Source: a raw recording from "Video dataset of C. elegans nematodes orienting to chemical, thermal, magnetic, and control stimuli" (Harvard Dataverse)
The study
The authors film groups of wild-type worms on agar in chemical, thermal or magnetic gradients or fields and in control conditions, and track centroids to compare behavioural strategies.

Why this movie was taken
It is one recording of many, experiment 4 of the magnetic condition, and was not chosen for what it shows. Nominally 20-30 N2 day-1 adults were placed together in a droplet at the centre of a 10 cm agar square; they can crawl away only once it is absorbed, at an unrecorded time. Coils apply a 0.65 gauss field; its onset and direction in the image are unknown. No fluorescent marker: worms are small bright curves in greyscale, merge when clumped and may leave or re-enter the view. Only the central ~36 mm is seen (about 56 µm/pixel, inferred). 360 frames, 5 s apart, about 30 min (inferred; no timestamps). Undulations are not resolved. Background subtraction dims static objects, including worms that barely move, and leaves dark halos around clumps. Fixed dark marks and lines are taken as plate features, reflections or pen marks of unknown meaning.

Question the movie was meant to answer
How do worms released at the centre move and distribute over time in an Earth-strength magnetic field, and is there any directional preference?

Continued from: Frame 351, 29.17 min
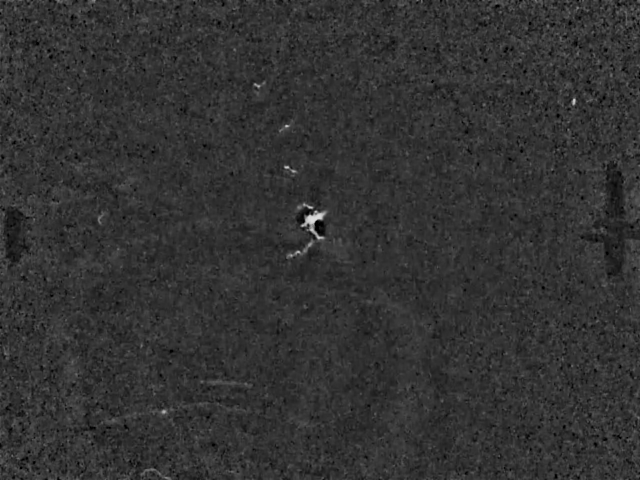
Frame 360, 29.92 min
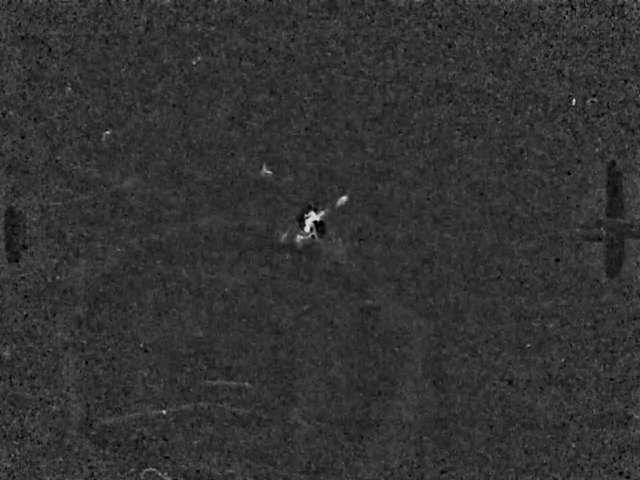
Escape from the clump continues almost to the end of the recording. A body stretches steadily from the upper flank, and by 29.92 min it lies separate about 2 mm from the group centre. It could still rejoin, as others have, and its thickness leaves two worms possible.

Below the clump, the reaching body draws in and the chain resolves into one compact worm about 2 mm from the centre, probably the orbiting one; the fainter spot beside it is a fixed mark present from the start. The worm then moves back against the group, while a thin body briefly stretches along the near flank. Even an animal that circled freely for two minutes can thus be regained by the clump.

Above, two worms approach each other, overlap by 29.5 min and end as one forked shape only about 1 mm from where they met, so contact here coincides with slowed dispersal, by chance or by touch. The outermost one keeps crawling outward, about 3.8 mm in 45 s (0.085 mm/s), and the distant worm sustains 0.1 mm/s with a slight bend.

Most of the group remains at the release point, and the few leavers' mixed, curving paths show no magnetic preference.

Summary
Worms crawl by passing dorsal-ventral bends along the body, and switching between forward runs, reversals and deep turns determines whether they disperse. Here release was slow and uneven. A tangled clump was present from 0 to 29.92 min. Early leavers were already separate at 0 min and one more pulled free by 0.5 min, but several stretched out and were drawn back or rejoined (3.3-8.3 min), perhaps through contact or residual liquid. Free worms alternated runs of roughly 0.1-0.17 mm/s with local turning, and one lingered near one spot for minutes before running inward (about 11 min). After a quiet spell, worms left at about 14.8 and 16.6 min, the first probably rejoining as the second departed, and escapes became more frequent from about 21 min, with three between 26.8 and 28.0 min. Long runs often followed wide arcs or loops, some returning toward the release point (16-28 min). At the end a thick body lay just outside the clump while another worm rejoined it. Most of the group probably never left, although overlap prevents a count, and on average only about two or three worms were more than 4 mm away at any time.

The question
The movie answers partly how worms distribute, but not whether the field guides them. Individual headings changed often: opposing courses by 12.75 min and loops between 17 and 28 min give no evidence of a fixed course. Positions, however, are skewed: about nine in ten sightings of worms more than 4 mm out lie in one half of the field, throughout the recording. That half held about 50% and 75% of such sightings in two cancelled-field recordings, and about 35-80% in three other recordings with the field, so no side is shared consistently and these few plates cannot separate the conditions. The clump also persists to the end in both cancelled-field recordings, so slow release needs no magnetic explanation. The same few animals are counted repeatedly, others left view, and the field's onset and direction are unknown. Elsewhere, single worms without any stimulus kept directed courses for tens of minutes, with no shared direction between animals (PMC3818405), and two independent attempts found no magnetic orientation (PMC5898909, PMC9985618). The skew therefore neither shows nor excludes a magnetic preference.

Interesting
First, escape is reversible: bodies separate and rejoin for almost 30 min, and at about 17 min one worm probably returned as another left. Liquid, touch or chemical attraction could hold them. I am fairly confident of the behaviour, not the cause. Filming the liquid film at higher magnification, varying droplet volume, and comparing touch-defective or pheromone-signalling mutants would help separate these.

Second, long runs often bend into arcs. A worm near the edge circled repeatedly in one sense (16.6-19.5 min), another made a near-loop around 22-23 min, and one swung through roughly 160° by 26.67 min. This could reflect a persistent dorsal-ventral bending bias or steering. I am confident of the arcs, despite some uncertain identities. Resolving posture and which side each worm lies on, with the field on, off and rotated, would test this.

Third, distant worms favour one half of the field. Plate tilt, moisture, temperature, exit point from the droplet or chance could explain this as well as magnetism. I am confident of the skew in this recording and have little confidence in any cause. Rotating plate and field independently across many blinded replicates would test it.

